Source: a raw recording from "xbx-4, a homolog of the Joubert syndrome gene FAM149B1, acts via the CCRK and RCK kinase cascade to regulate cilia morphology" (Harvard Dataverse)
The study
The authors examine XBX-4, the worm homolog of the Joubert syndrome protein FAM149B1, in sensory cilia. They filmed GFP-tagged XBX-4 in amphid, phasmid and AWA cilia, in wild type and in dyf-18 mutants (DYF-18 is the worm CCRK kinase), for kymograph analysis. All deposited recordings are included, whether or not the authors used them, so this one may be uneventful.

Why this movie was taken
It is one of the wild-type AWA recordings. It shows the head of a live worm, imaged at the cilia of the AWA olfactory neuron. Grey is XBX-4::GFP, expressed from a gpa-4-derived AWA promoter (promoter and tag order inferred from the file name); dendrites and tissue autofluorescence may also appear. Single plane, one channel (488 nm), 151 frames about 0.301 s apart, 0 to 45.1 s; 512 x 512 px, 0.133 µm per pixel, no printed clock or scale bar. No stimulus is recorded; age, immobilisation and orientation are unknown. Frames are lightly smoothed, with fixed contrast, gamma 0.54 and no bleach correction; the brightest spots may clip. The stack was probably motion-aligned, so shifting black borders and whole-image jumps or rotations can be artefacts.

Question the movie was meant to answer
How is XBX-4::GFP distributed in wild-type AWA cilia, and does its position or brightness change over time?

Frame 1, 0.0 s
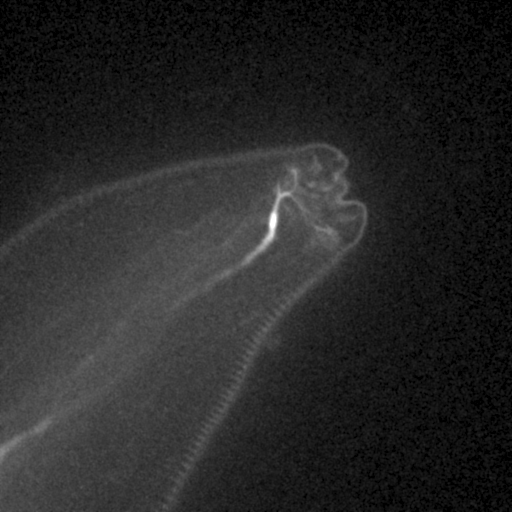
The AWA olfactory neuron sends a dendrite from its cell body, outside this view, to the nose, where it ends in a cilium. Other work shows that AWA cilia detect odorants such as diacetyl through the receptor ODR-10, and that their fine branches lie within the amphid sheath glia rather than opening to the outside. Intraflagellar transport (IFT), with kinesin-2 motors outbound and dynein inbound, builds and maintains the cilium, and kinases including DYF-18 tune it. The recording asks where XBX-4 resides in this pathway and whether it moves with IFT-like traffic or stays put.

At the start, XBX-4::GFP is strongly concentrated near the dendrite's end, in a swelling a few micrometres long that is probably the ciliary base and adjoining periciliary region. The protein continues more weakly through a short stalk into thin processes, one short and curled, another running several micrometres across the nose, which fits AWA's branched cilium. It also fills the distal dendrite, which fades and reappears farther back as it leaves and re-enters the focal plane. Ridged cuticle and lips probably glow by autofluorescence. XBX-4 therefore appears base-enriched but not base-restricted; one frame cannot distinguish a stable pool from rapid exchange.

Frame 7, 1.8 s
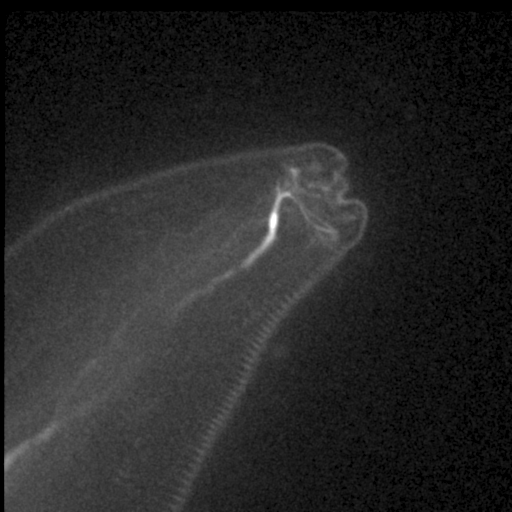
The worm's head shifts and tilts slightly, while XBX-4 keeps its distribution in the AWA neuron. The swelling at the probable ciliary base stays the brightest site, with the same length and outline, so the pool there shows no net gain or loss over 1.8 s. Unchanged brightness would also fit balanced exchange with the dendrite.

The fine processes do look different: the one crossing the nose now resolves into at least two thin strands, and the short curl beside the stalk looks more like a compact spot. The dendrite behind the base also becomes sharper. Because cuticle and dendrite are displaced together, a small tilt bringing other parts into focus explains this better than branch growth or XBX-4 redistribution.

In other worm cilia, IFT at roughly 0.5 to 1 µm/s would cover about 1 to 2 µm in this time. No distinct XBX-4 particle can be followed over such a distance here, though the diffuse signal could hide weak traffic.

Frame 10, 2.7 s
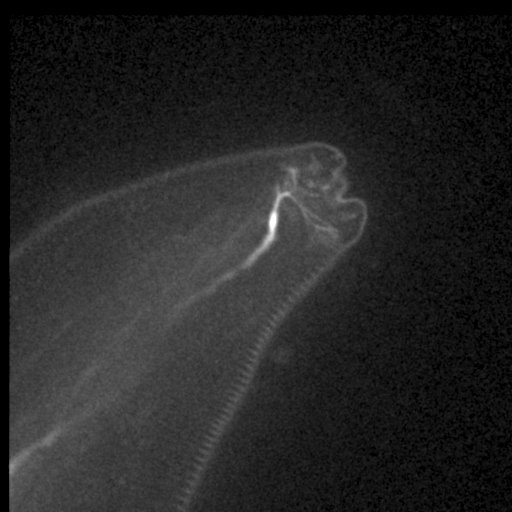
The AWA neuron keeps its XBX-4 distribution over this 0.9 s. The pool at the probable ciliary base remains the brightest site, with no visible net change. The thin strands across the nose stay connected to it through the stalk and show no clear sign of extension or retraction.

The proximal dendrite offers a useful test of transport: its brighter, thickened patch keeps nearly the same place along the process once the small whole-head displacement is discounted. A carrier moving steadily at about 1 µm/s would have travelled nearly a micrometre, so this patch is more likely a local swelling or a well-focused stretch of dendrite than moving cargo. The faint stretch between the dendrite's sharper parts varies in clarity without a directional pattern, consistent with small focus changes. This supports a persistent XBX-4 pool, but individual molecules could still exchange, or move in particles too dim to resolve.

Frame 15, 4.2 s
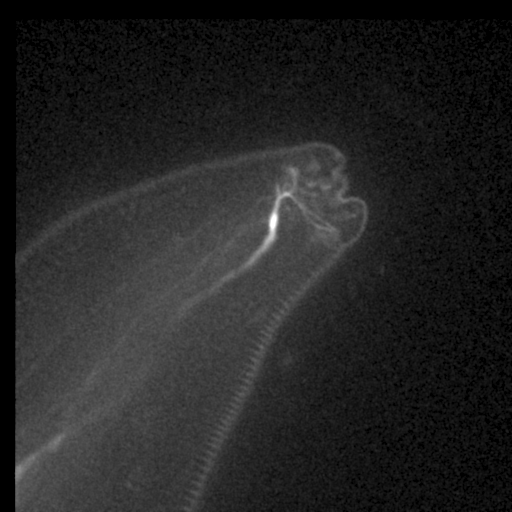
The worm's nose swings slightly to one side, and the bright XBX-4 pool in the AWA neuron begins to dim. Over 1.5 s the proximal dendrite shifts by about 0.8 µm relative to the nose, mostly across its own axis, while staying almost still against the alignment border. The nose is therefore bending away from a nearly stationary head behind it, probably through weak residual muscle activity or drift. The dendrite's thickened patch advances only about 0.3 µm along the process, roughly 0.2 µm/s, which the bending explains better than cargo transport.

The swelling at the probable ciliary base loses at least 7% of its signal (it clips, so the true loss may be larger), and the dendrite just behind it loses about 17%. The strands crossing the nose hold their brightness, so this looks like the base starting to leave focus rather than losing protein. Both strands persist without measurable growth, and no XBX-4 particle can be followed along them, although dim traffic could be missed.

A faint line parallel to the distal dendrite becomes clearer. It could be the partner AWA dendrite or autofluorescent head tissue, entering focus as the head tilts. Since it runs roughly toward the proximal bright segment, my earlier assumption that this segment belongs to the same dendrite is uncertain.

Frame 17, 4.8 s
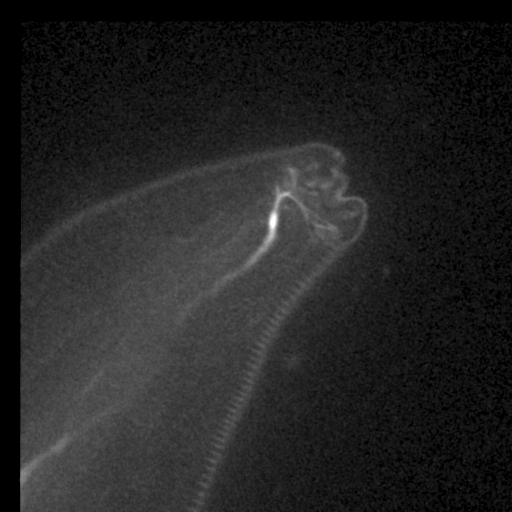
The worm's head keeps bending gently, and this slides a new stretch of the probable AWA dendrite into focus. The proximal segment, which ended at its thickened patch, now continues toward the nose as a thin XBX-4 line, faint at first and then clearer. Roughly 10 µm sharpens within 0.6 s, more than ten times faster than typical motor-driven transport, so a focus change explains it better than XBX-4 moving in. The patch shifts about 0.7 µm relative to the nose, almost all of it sideways to the dendrite, as the bending tissue would carry it.

The newly visible line curves toward the distal dendrite, which favours my original reading that both segments belong to one dendrite. A second, steeper faint process also leaves the patch, however, so the thickening may partly be a place where two processes meet or cross in projection.

The pool at the probable ciliary base keeps fading: the swelling drops by roughly a further 6% and the dendrite just behind it by about 16%, while the strands crossing the nose do not dim. Opposite behaviour in neighbouring parts of one cell within 0.6 s again suggests focus rather than XBX-4 leaving. The strands lie closer together and look more kinked toward their ends, probably because the nose tilts; no XBX-4 particle can be followed along them.

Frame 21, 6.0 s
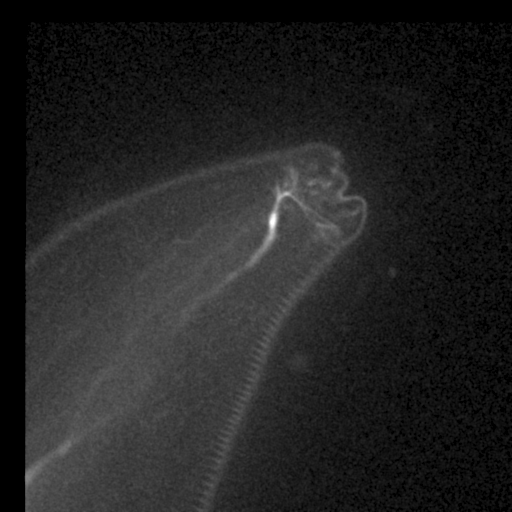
The worm's nose swings a little farther, and the base of the AWA cilium goes clearly out of focus. The swelling loses about another 10% of its signal, reaching roughly three quarters of its starting value, and the dendrite just behind it falls to little more than half. The stalk dims too, yet the strands crossing the nose stay near their starting brightness. Loss of protein or bleaching should not spare them, so a tilt that moves the base away from the focal plane is the likelier cause.

The thin XBX-4 line ahead of the dendrite's patch remains traceable until about 5.4 s and then fades. It weakens along its length rather than from one end, which again supports focus over protein delivery. The faint parallel line also blurs, so its identity stays open.

The patch shifts by about 0.7 µm relative to the nose, but it hardly moves against the alignment border, so the nose is bending relative to the head behind it and the patch is not travelling cargo. Short processes beside the stalk now look more like a fork, and the strands crossing the nose look straighter, probably through tilt rather than remodelling. No moving XBX-4 particle is resolved.

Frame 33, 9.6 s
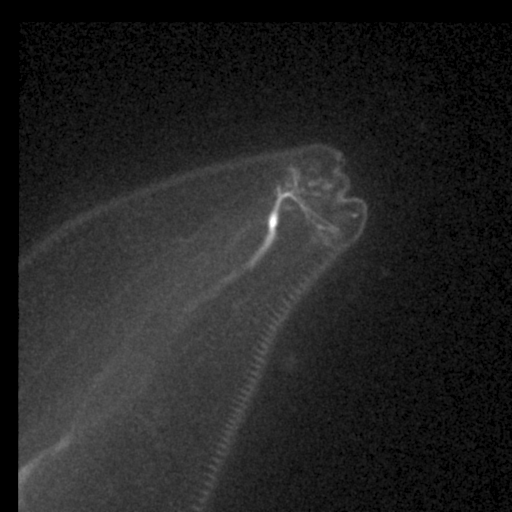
The base of the AWA cilium stays dim through this interval, lowest at about 7 to 8.5 s, and only begins to recover by 9.6 s. The dendrite just behind the swelling sits near half its starting signal, whereas the strands crossing the nose are 20 to 35% brighter than at the start. The focal plane therefore probably lies closer to the strands than to the base, and the XBX-4 pool need not have changed.

The dendrite's patch moves only about 0.15 µm along its process relative to the nose, whereas cargo moving steadily at 1 µm/s would have gone 3 to 4 µm. It shifts about 0.7 µm sideways, as the nose begins to swing back from its bend. The patch looks less swollen now and simply marks where the dendrite leaves focus, so part of the "swelling" I described was probably focus-dependent.

Across the nose, the AWA processes separate again into at least two strands, and the short fork looks narrower; their attachment and reach are essentially unchanged, so tilt remains likelier than branching. A compact spot inside the lip sharpens late, probably lip cuticle or a process entering focus. No XBX-4 particle can be tracked along the strands, though dim transport remains possible.

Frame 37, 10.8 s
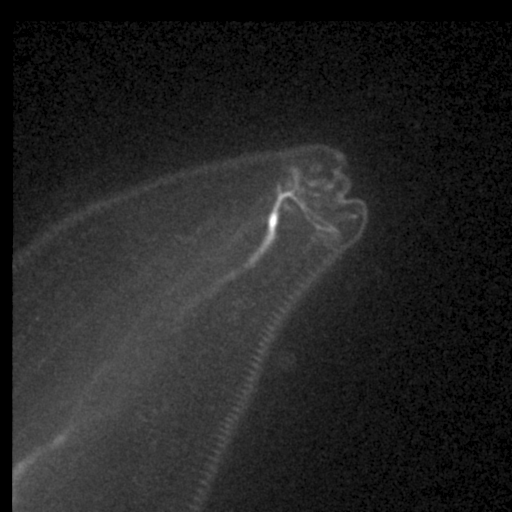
The AWA neuron keeps its XBX-4 distribution over another 1.2 s, with the probable ciliary base still well below its starting brightness and recovering by only a few percent. Both strands crossing the nose keep their attachment and reach. They now separate more clearly along their middle and seem to converge near their ends, which probably reflects a small tilt rather than remodelling.

Farther back, the dendrite's patch shifts about 0.6 µm relative to the nose, nearly all of it across the dendrite's own axis. Motors move cargo along microtubules, so this is the head swinging back from its earlier bend rather than dynein-driven transport.

Ahead of the patch, a faint stretch of process comes and goes, and by 10.8 s it extends several micrometres from the patch. Its flickering visibility, without a steadily advancing front, again favours focus over XBX-4 delivery. It is too faint to show whether it joins the distal dendrite, so that connection remains probable, not proven. No travelling XBX-4 particle is resolved.

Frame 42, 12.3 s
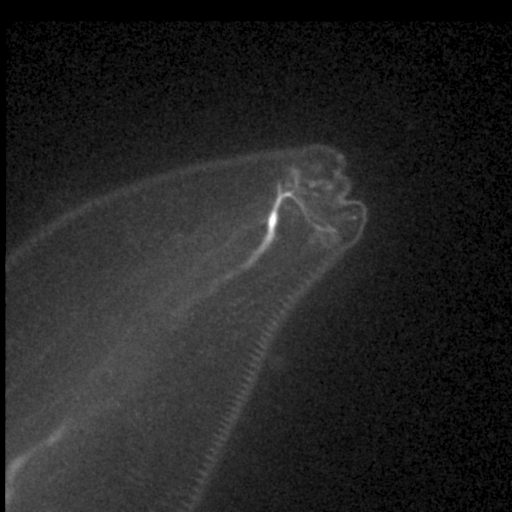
The base of the AWA cilium comes back toward focus, and its XBX-4 signal recovers. The swelling regains roughly 10% of its starting value, the dendrite just behind it rises from about 57 to 65%, and the stalk is nearly back to its starting level. Because the stalk, swelling and dendrite brighten together within 1.5 s, without a front spreading from either side, refocusing explains this better than new protein arriving.

The dendrite's patch moves about 0.5 µm relative to the nose, mostly sideways across the dendrite's own axis and about 0.2 µm back along it. The sideways part points to head swing, and the rest is too small to be cargo moving steadily at motor speed.

The faint process ahead of the patch fades again, so its link to the distal dendrite remains unproven. Across the nose, the two separated strands now look like nearly one kinked line, with a soft haze beside their ends. Because their attachment and reach are essentially unchanged, tilt or defocus explains this better than fusion, retraction or XBX-4 release. No XBX-4 particle can be followed along them.

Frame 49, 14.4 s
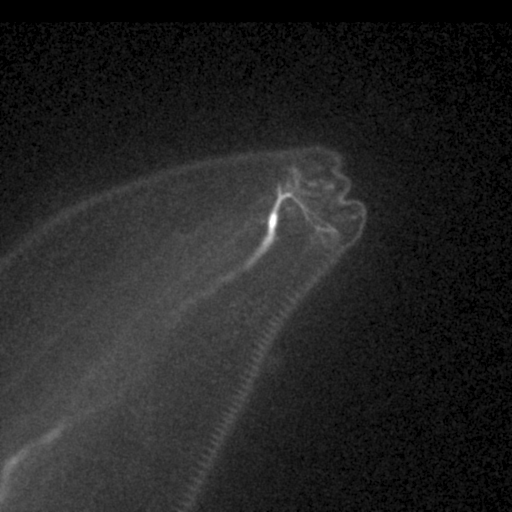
The XBX-4 signal at the AWA ciliary base continues to recover as focus returns. The dendrite just behind the swelling climbs from about 65 to 76% of its starting level, while the swelling itself, which is at or near clipping, hardly changes. Across the nose, the nearly single line separates again into fine strands that spread near their ends, while their attachment and reach stay essentially the same. This return supports a small tilt or focus change at 12.3 s, rather than fused or retracted branches. The compact spot inside the lip softens over the same interval, as expected if it lies at a slightly different depth.

The dendrite's patch does not move measurably along its process, although steady transport at 1 µm/s would have carried cargo about 2 µm; it shifts about 0.65 µm sideways with the swinging head. Ahead of it, a faint process becomes slightly more visible, but a gap before the distal dendrite remains, so their continuity is still unproven. No travelling XBX-4 particle is resolved, although balanced exchange or dim transport could continue unseen.

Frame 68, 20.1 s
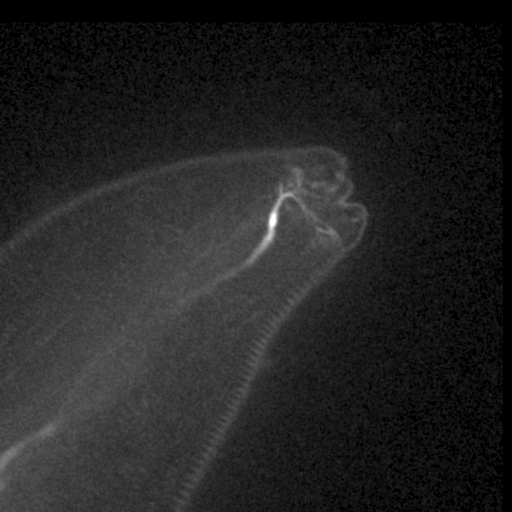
The AWA neuron keeps XBX-4 concentrated at the probable ciliary base for another 5.7 s. The dendrite just behind the swelling reaches about 85% of its starting signal by 20.1 s, its best recovery since the early dimming, so most of that loss was reversible and probably came from focus. IFT at 0.5 to 1 µm/s would cross about 3 to 6 µm in this interval, yet no XBX-4 particle stands out along the fine processes. The strands merge and separate again while their attachment and reach stay similar, so tilt remains likelier than remodelling.

The dendrite's patch shifts about 0.7 µm relative to the nose, mostly sideways and only 0.3 µm back along its process, far too little for retrograde cargo moving steadily. Nose and tissue both slide by about 1 µm against the alignment border, so most of the motion is the whole head drifting, with slight bending. The faint line parallel to the dendrite is slightly clearer, but its identity stays open. Balanced exchange or dim transport could still maintain the pool unseen.

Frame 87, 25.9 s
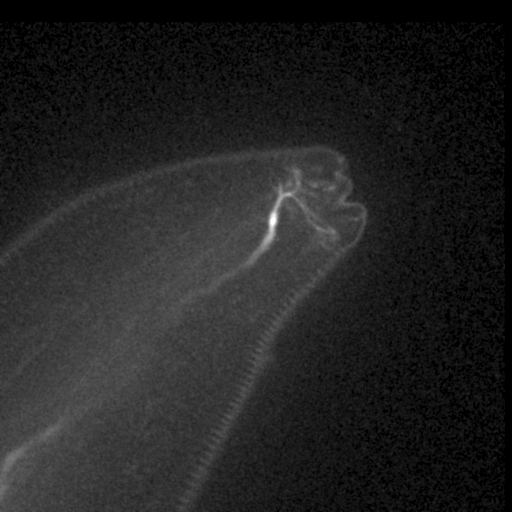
XBX-4 probably travels outward through the stalk of the AWA cilium in this interval. From about 22.6 to 25 s a faint local brightening, roughly 10% above the local average, advances nearly 2 µm from the middle of the stalk toward the bend where the fine processes begin, at about 0.75 to 0.8 µm/s. Known IFT complexes move outward at 0.75 to 0.79 µm/s in the middle segments of worm cilia, pulled by both kinesin-2 motors (PMC3112216), so the speed fits IFT. The track is short and close to the noise, so I take it as probable. No comparable particle appears in the strands beyond the bend or in the dendrite.

The swelling keeps its place, but the dendrite just behind it falls from about 85 to 71% of its starting signal. Slight defocus, perhaps with bleaching, is a likelier cause than loss of protein.

Head movement is small: the proximal dendrite shifts about 0.5 µm relative to the nose, from slight bending. The dendrite and parallel line both curve where they leave the view, as neighbouring processes would, but this does not identify the second line. The strands across the nose separate, nearly merge and separate again with the same attachment and reach, which fits focus changes.

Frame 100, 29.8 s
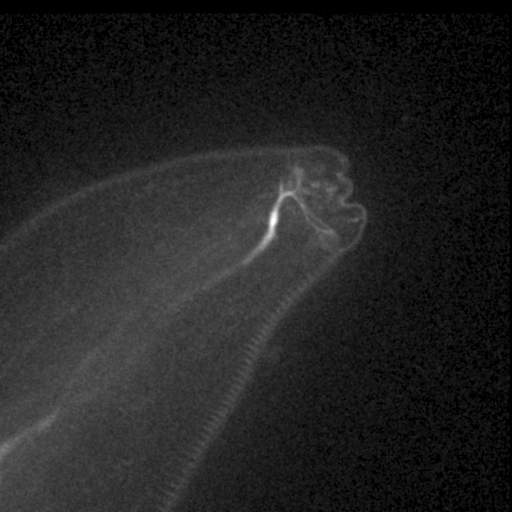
The worm's head swings slightly, while XBX-4 in the AWA neuron keeps its distribution. The proximal dendrite shifts about 1.1 µm relative to the nose, mostly in the last 1.5 s and mostly across its own axis. This is opposite to the small shift of the preceding seconds. Both nose and tissue move against the alignment border, so the head is drifting as well as bending.

The dendrite's patch moves only about 0.3 µm along its process, away from the nose, whereas cargo at 1 µm/s would have gone nearly 4 µm. Two faint traces leave the patch, one roughly in line with the distal dendrite and one steeper. This fits continuity of the dendrite, but the patch may also be where two processes meet or cross in projection.

The dendrite just behind the swelling regains about 10% of its starting signal as the head returns, consistent with focus. The two strands across the nose show no convincing net change. Weak outward streaks may continue in the stalk, but no single XBX-4 particle stands out clearly from the noise.

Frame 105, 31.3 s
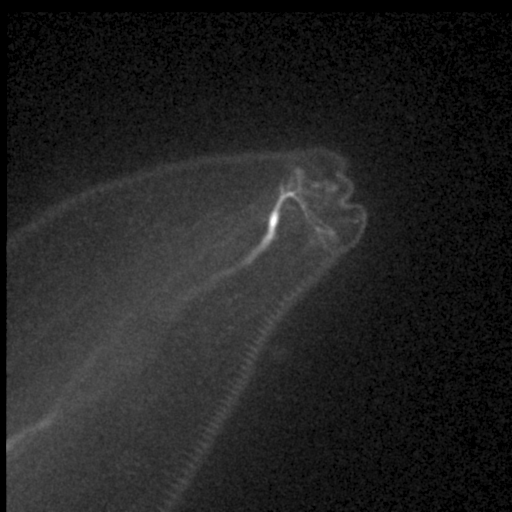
The worm's head now moves nearly as one unit, while XBX-4 in the AWA neuron keeps its distribution. The dendrite's patch and nearby cuticle ridges stay almost fixed relative to the nose, whereas a speck outside the worm and the image border shift together by about 1 µm. If that speck is fixed debris, nose and head slid together with little bending, probably through weak muscle activity or passive drift. The patch's stability against the tissue also argues against steady cargo transport, which at 1 µm/s would cover about 1.5 µm.

The distal dendrite becomes traceable slightly farther back as the patch, the lip spot and part of the outer cuticle soften. These opposite changes suggest a small tilt, not XBX-4 moving along the dendrite. The ends of the strands across the nose blur into a forked haze, and the short prongs beside the stalk separate, probably for the same reason. The pool at the probable ciliary base shows no convincing net change, and no travelling XBX-4 particle is resolved.

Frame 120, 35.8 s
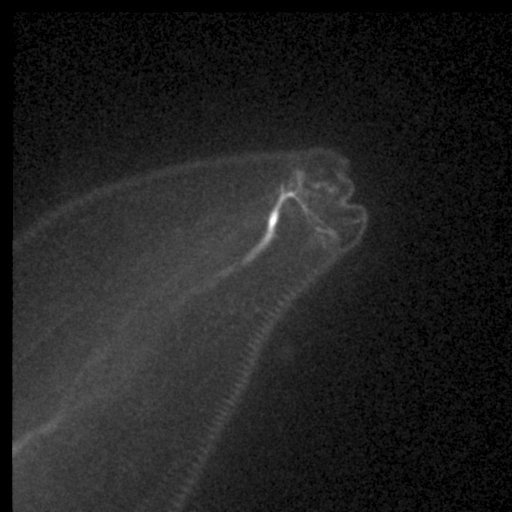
The AWA neuron keeps its XBX-4 pool at the probable ciliary base for another 4.5 s; the swelling holds its brightness, while the dendrite just behind it slips from about 74 to 67% of its starting level, within what focus and bleaching could cause. The haze at the ends of the strands crossing the nose resolves again into fine, diverging lines with similar attachment and reach, so the blur at 31.3 s was probably tilt rather than lost or released protein.

Farther back, the dendrite's patch creeps about 0.4 µm toward the nose along its process, less than 0.1 µm/s and too slow for a motor-driven carrier. In roughly the last second it jumps nearly 1 µm sideways. That jump is a head swing: it crosses the dendrite's axis, and nearby cuticle shifts too.

The faint process ahead of the patch comes and goes without an advancing front. IFT at 0.5 to 1 µm/s would cover about 2 to 4.5 µm, yet no single XBX-4 particle stands out in the stalk or the strands, although dim traffic or balanced exchange remains possible.

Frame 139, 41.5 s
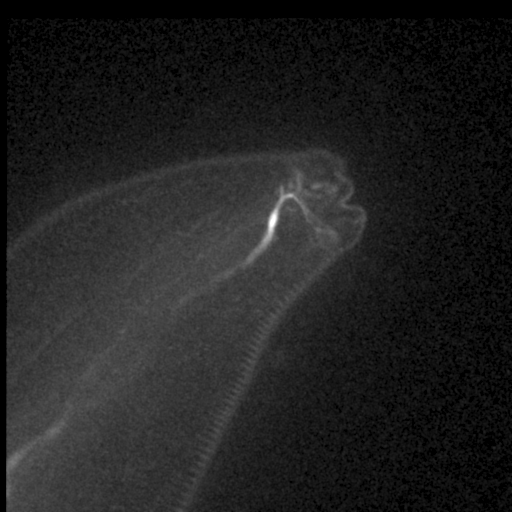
XBX-4 travels outward through the stalk of the AWA cilium, in the clearest transport seen so far. From about 37.3 to 40.1 s a brightening, roughly 10% above the local average, advances nearly 2 µm from mid-stalk to the bend where the fine processes begin, at about 0.6 to 0.7 µm/s. This is close to the 0.75 to 0.79 µm/s of anterograde IFT in the middle segments of worm cilia (PMC3112216). Nothing comparable moves inward, and the signal fades at the bend, where the carrier may enter one of several branches or leave focus. XBX-4 probably rides IFT trains, or moves with a cargo that does, although one colour cannot show this.

The head swings meanwhile. The proximal dendrite shifts about 1.4 µm sideways relative to the nose by 38 s and returns more than halfway by 41.5 s, while moving little along its axis, so its patch is not cargo. The stalk track moves within the aligned ciliary base, and the dendrite shows no such directional signal.

Late in the interval, tiny points appear in the head; most lie off the dendrite's path and none can be followed, so noise or autofluorescent granules are likelier than cargo. The ends of the strands soften into haze, probably from focus. The pool at the probable ciliary base shows no convincing net change.

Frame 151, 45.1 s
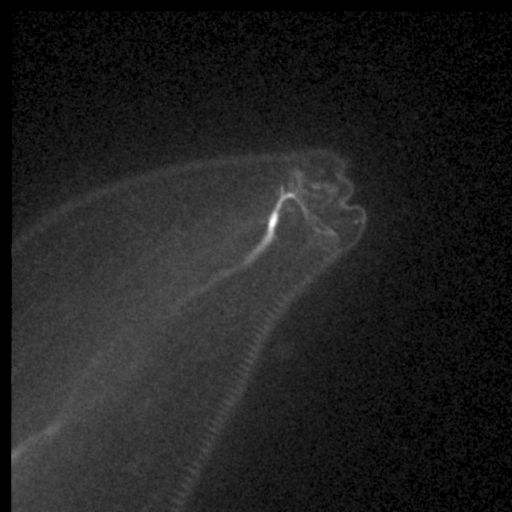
The AWA neuron ends the recording with XBX-4 still concentrated at the probable ciliary base and probably still moving outward through the stalk. From about 41.5 to 45 s a faint brightening advances nearly 2 µm along the stalk at about 0.5 µm/s, with no matching inward track. It is weaker than the one at 37 to 40 s, but its direction agrees and its speed is somewhat slower, so continuing anterograde IFT is likely.

The haze at the ends of the strands crossing the nose resolves again into fine, kinked lines with similar attachment and reach, while the lip spot sharpens and the parallel line fades. These opposite changes again point to tilt or focus rather than remodelling. The dendrite's patch stays in place along its process and shifts about 0.3 µm sideways; its leading end only appears to retreat because it fades. The tiny points seen at 41.5 s do not persist, which fits noise.

Over 45 s, this neuron therefore keeps a base-enriched XBX-4 pool extending into its processes and dendrite, with faint outward transport detectable in the stalk. The pool may exchange its molecules through that traffic, but its turnover cannot be measured here.

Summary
AWA sends a dendrite to the nose, where it ends in a branched olfactory cilium. Here XBX-4::GFP is concentrated from 0 to 45.1 s in a swelling that is probably the ciliary base and adjoining periciliary region. Weaker signal fills the stalk, fine processes and distal dendrite.

This layout persists without convincing growth or retraction, but XBX-4 is not motionless. In the stalk, faint brightenings move outward at about 0.5 to 0.8 µm/s, most clearly at 37.3 to 40.1 s and probably at 22.6 to 25 s and 41.5 to 45 s. Over the whole recording, outward movement in the stalk outweighs inward by about 2.5 to 1, whereas the dendrite, the strands crossing the nose and neighbouring tissue show no such bias. Anterograde IFT in the middle segments of worm cilia runs at 0.75 to 0.79 µm/s (PMC3112216), so these are probably IFT-like carriers.

The base also dims and recovers. Between 4 and 8 s the swelling falls to about 70% of its starting signal and the dendrite just behind it to about half, while the strands brighten; both base and dendrite then partly recover by 20 s. Opposite changes within one cell point to tilt and focus. The nose bends by up to about 4 µm sideways relative to the proximal dendrite, but the dendrite's patch stays within about 1.4 µm along its axis, so it is not cargo.

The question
The movie answers both halves, the second only faintly. XBX-4 is enriched at the probable ciliary base, and extends into the processes and back along the dendrite (0.0, 29.8 and 45.1 s). Without a base or transition-zone marker, the exact compartment is inferred.

The pool's position stays constant relative to the nose, while a small moving fraction travels outward in the stalk. Brightness changes, but mostly reversibly. By the end, the swelling is about 10% dimmer and the dendrite behind it about 35% dimmer than at the start; focus and bleaching (surrounding tissue loses about a fifth) can account for much of this, and clipping hides the true loss in the swelling. No inward traffic is resolved. In the strands, weak particles could still be missed.

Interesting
First, XBX-4 moves outward in the stalk but cannot be followed beyond the bend into the branches. Carriers may split among branches, unload there or leave focus. A dyf-18 mutant recording from the same set shows far stronger outward XBX-4 tracks, at about 0.4 µm/s near the base and 0.7 µm/s farther out. DYF-18 might limit XBX-4 loading onto trains, or the mutant's thicker cilium may simply make traffic easier to see. Two-colour imaging with an IFT protein, in both genotypes and at matched focus, would separate these.

Second, the signal behind the swelling stays strong over several micrometres of distal dendrite before fading. It might be a periciliary reserve that supplies the stalk, or a soluble pool. Z-stacks with a membrane marker, plus FRAP of the base and dendrite, would test this.

Third, two faint processes leave the dendrite's patch and diverge toward the nose. One leads toward the distal dendrite; the other may be the partner AWA dendrite or unrelated tissue crossing in projection. A three-dimensional stack with an AWA-specific membrane marker would decide this, and would also show which strands at the nose are AWA branches.

